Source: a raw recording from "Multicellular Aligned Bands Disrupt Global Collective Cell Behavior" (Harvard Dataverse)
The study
The authors grow primary pig aortic valve interstitial cells on microcontact-printed collagen islands on soft gels, and study how the confined cell groups behave over days in culture. Other experiments in the archive include time-lapses and calcium depletion with EDTA; numbering does not link islands between experiments.

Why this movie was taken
It is one of a collection of untreated islands, each imaged about daily on culture days 1-4. The island is circular, nominally 400 µm across, on a ~20 kPa polyacrylamide gel, in DMEM with 10% FBS. Cell type is inferred from the paper. Single panel, grey, 10x phase contrast, no fluorescent marker shown; about 1 µm per pixel (inferred). Four frames: 0.0 h (day 1, about 24 h after seeding), 27.4, 50.8 and 80.1 h. Single cells cannot be followed between frames. The island was relocated and cropped at each visit, so focus, contrast and position vary; black margins lie outside the camera field. Background was evened out and one fixed contrast applied. Per the paper, medium was changed every 48 h and a caspase dye (not shown) was added before imaging. 27-1 and 27-2 are two islands from one camera field.

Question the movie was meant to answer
How do the cells' arrangement and shape, and their coverage of the island, compare from day to day?

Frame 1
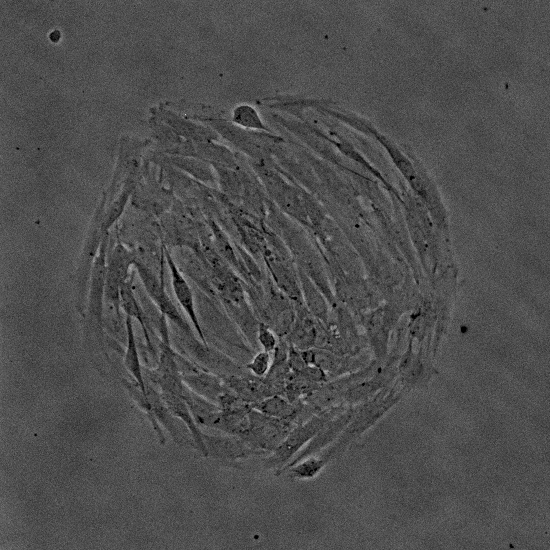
Valve interstitial cells are the fibroblast-like cells that build and maintain the matrix of the aortic valve leaflet. In culture on stiff supports they often become contractile myofibroblasts, pulling on the substrate through focal adhesions and on each other through cell-cell junctions. Here the printed collagen gives them a circular adhesive patch, while the bare gel around it offers little to grip. The group must therefore balance its tension within a fixed boundary, and the daily visits ask whether its order, cell shape and coverage hold as cells divide, die or contract.

About a day after seeding, the cells have already spread into a nearly continuous layer that fills the circle, with no large bare gap. Around most of the rim, elongated cells lie along the curved border, as they commonly do at an adhesive edge; the exception is the upper left, where many spindles end against the border. Across much of the interior, spindle cells run parallel on a shared diagonal, so neighbours are already aligned. Below the centre this order breaks down into shorter, more polygonal cells, probably where the diagonal cells meet those following the lower-right rim. Several dark, slender cells seem to lie over flatter neighbours. A few compact, haloed cells, including a close pair, are poorly spread; they could be dividing, late to attach or detaching, and one frame cannot say which.

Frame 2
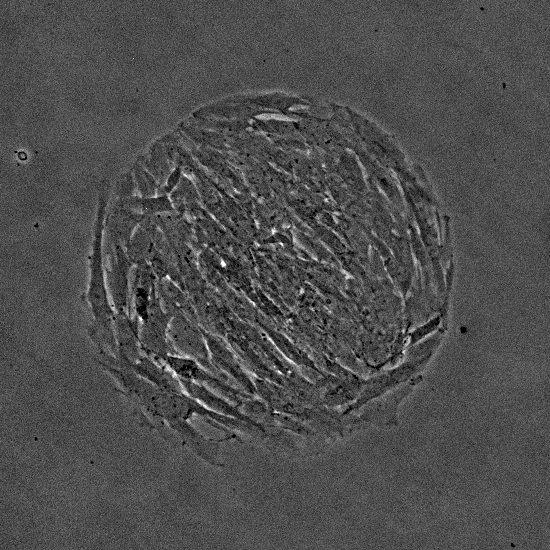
The cells have brought more of the island into one shared alignment while keeping it full. The interior axis has turned about 15 degrees, from steep to nearly an even diagonal, and it now continues below the centre, where shorter polygonal cells lay a day ago, so that disorder was not a fixed feature. Elongated cells in other crowded cultures line up with their neighbours, and a local group rotating into register with the rest would give this result. Cells still follow the rim at both sides, and at the lower right a band of long cells lies along the border, across the ends of the diagonal spindles. The borders between interior cells stand out more, but their spacing across the axis is about the same as yesterday, so tighter packing is not established; the layer was probably already near confluence.

The conspicuous haloed cells are gone, but whether they spread, divided or detached is unknown. A few short, dark cells lie across their neighbours' axis, and two near the left and lower-left rim are coarsely granular, possibly stressed. The lower margin is scalloped between pointed corners, consistent with cells pulling between anchored points, though only slit-like gaps near the top clearly suggest any opening.

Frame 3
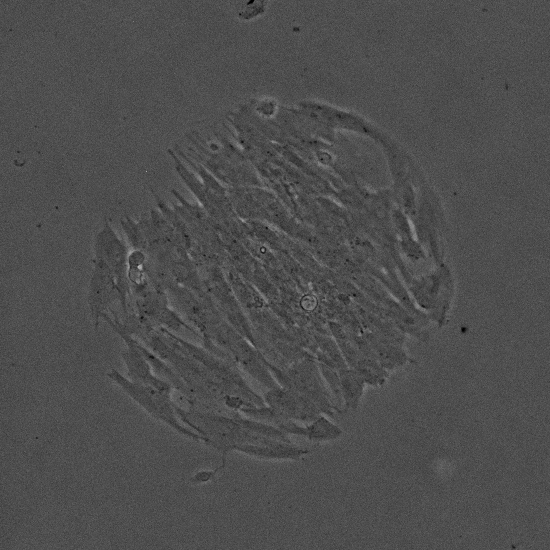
The cell sheet has begun to lose its hold on the island edge, mainly at the two ends of its shared diagonal. The layer spans only about 250 µm along that axis through its middle, against about 360 µm a day ago, and covers roughly four-fifths of the patch. At the upper left, end-on cells leave a comb of tapered tips, as if pulled back from the border. At the lower right, the cells that lay along the rim a day ago are no longer there, and a ragged step of diagonal cell ends is exposed instead. Contraction along the cells' length could load both margins most, but the lower-right change also fits rim cells detaching or moving away first, and force was not measured. Cells along the upper-right rim still trace the circle, and a small notch has opened at the lower left.

A smooth-edged, pale area inside the upper-right rim may be a new gap, or one very thin cell. Elongated pale spaces also lie between aligned cells toward the lower left, though weak contrast leaves open whether they are bare. Several rounded bodies sit on or within the layer, and one small cell lies off the lower edge on a thin tether; these could be detaching, dying or, for some, dividing. The interior keeps its alignment, so edge failure has come without loss of order inside.

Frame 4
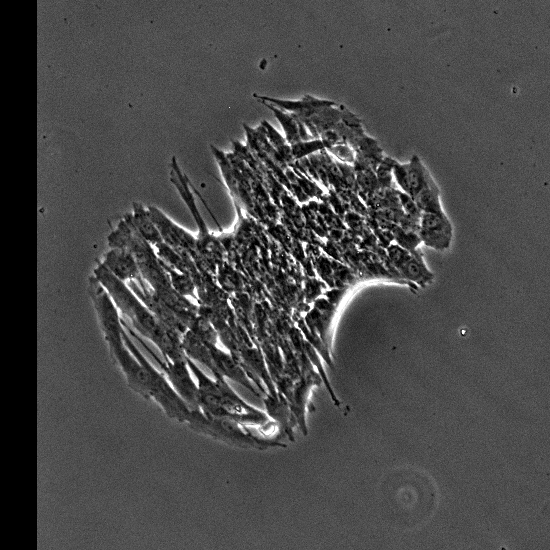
The sheet has given way at both ends of its shared axis, so the island no longer stays covered. The upper-left and lower-right margins, already frayed, are now deep, smooth bays; the layer covers about two-thirds of the patch, and the waist between the bays is roughly 140-210 µm, while the two flanks still reach almost to the old border. Concave edges slung between anchored points suggest a sheet under tension, which fits failure of end-on adhesion. Slender cells still reach across the upper-left bay toward the old border, probably holding there while neighbours let go. The bays' strong halo suggests a thickened, heaped-up edge, though contrast is higher overall.

Cells between the bays look shorter and more compact, and their alignment is weaker and turned steeper. Inward recoil could do this, but compact central cells also appear by this day in another untreated island that keeps nearly all its edge, so compaction does not require the bays. Toward the lower left, cells keep their alignment and follow the rim, with lens-shaped gaps between them; paler spaces lay there a day earlier, so the gaps may have widened or simply become clearer. The pale area inside the upper-right rim is now mostly occupied by cells, so any opening there has not grown, but that rim has become jagged. Most rounded bodies and the tethered cell are gone, so cell loss may have contributed; daily imaging cannot separate sudden tearing from gradual retraction.

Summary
Valve interstitial cells probably pull on one another and on the gel, and the island survives while its adhesions bear that load. At 0 h, about a day after seeding, spread spindle cells filled the printed circle, sharing a diagonal over much of the interior, following most of the rim and staying disordered below the centre. By 27 h the alignment had turned about 15 degrees and extended into that disordered region, with no clear change in cell spacing. By about 51 h (frame labelled 53 h), the layer had drawn back at both ends of the diagonal, leaving tapered tips at the upper left and, at the lower right, a ragged step where cells lying along the rim were gone. By 80 h those margins were deep, concave bays, cells between them were compact and less aligned, and lens-shaped gaps lay between aligned cells toward the lower left. This pattern fits contraction along the shared axis overcoming edge adhesion. Loss of rim cells could also have started it, and neither force nor death was measured here.

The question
The movie answers this partly. Coverage is clearest: about 95% and 93% of the patch at 0 and 27 h, 79% at about 51 h after loss at two opposite margins, and 65% at 80 h, when the island is waisted and also has internal gaps (hand-drawn outlines, gaps not subtracted). Arrangement is also fairly clear: the shared diagonal spreads between 0 and 27 h, holds at about 51 h, and weakens and turns in the centre at 80 h while persisting toward the lower left. Cell shape is less certain. Spindles predominate early and shorter, compact cells are evident late, but changing focus and contrast affect the borders. One untreated island seen daily gives no cell counts, cause or timing of failure. Among three other untreated islands checked, none lost as much of its edge by 80 h, so this one is a strong case.

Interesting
1. The layer fails at both ends of its alignment axis, first visible at about 51 h. Another well-aligned untreated island (8-2) shows, by 80 h, a smaller notch and a haloed opening at the two ends of its own diagonal, while one with poor early alignment (9-2) keeps nearly all its edge. Cell orientation may therefore set where stress concentrates, although in confluent epithelial layers stress and cell shape can point in different directions (PMC11059169). The location is clear, the cause moderately likely. Test with traction force microscopy across many islands, with and without myosin inhibition, and compare failure sites with earlier orientation.

2. Cells have not refilled the bays at 80 h, and only slender cells or processes extend into them. Either tension prevents respreading, or the collagen was pulled off or degraded. Rat embryonic fibroblasts on circular patterns also condense and lose area on soft supports but not on stiff ones (PMC8478414), so tension alone could be enough. The bare areas are clear, but I cannot choose between these. Fluorescent collagen, followed by relaxing the cells, would separate them.

3. Lens-shaped gaps at 80 h run parallel to the cells toward the lower left, and similar gaps appear in island 8-2, so side-to-side contacts may be weaker than end-to-end ones, though dying cells could leave similar holes. Paler spaces were already there at about 51 h, so their onset is uncertain. I have low to moderate confidence. Frequent time-lapse with labelled cadherin and the caspase dye would show whether junctions part or cells vanish first.

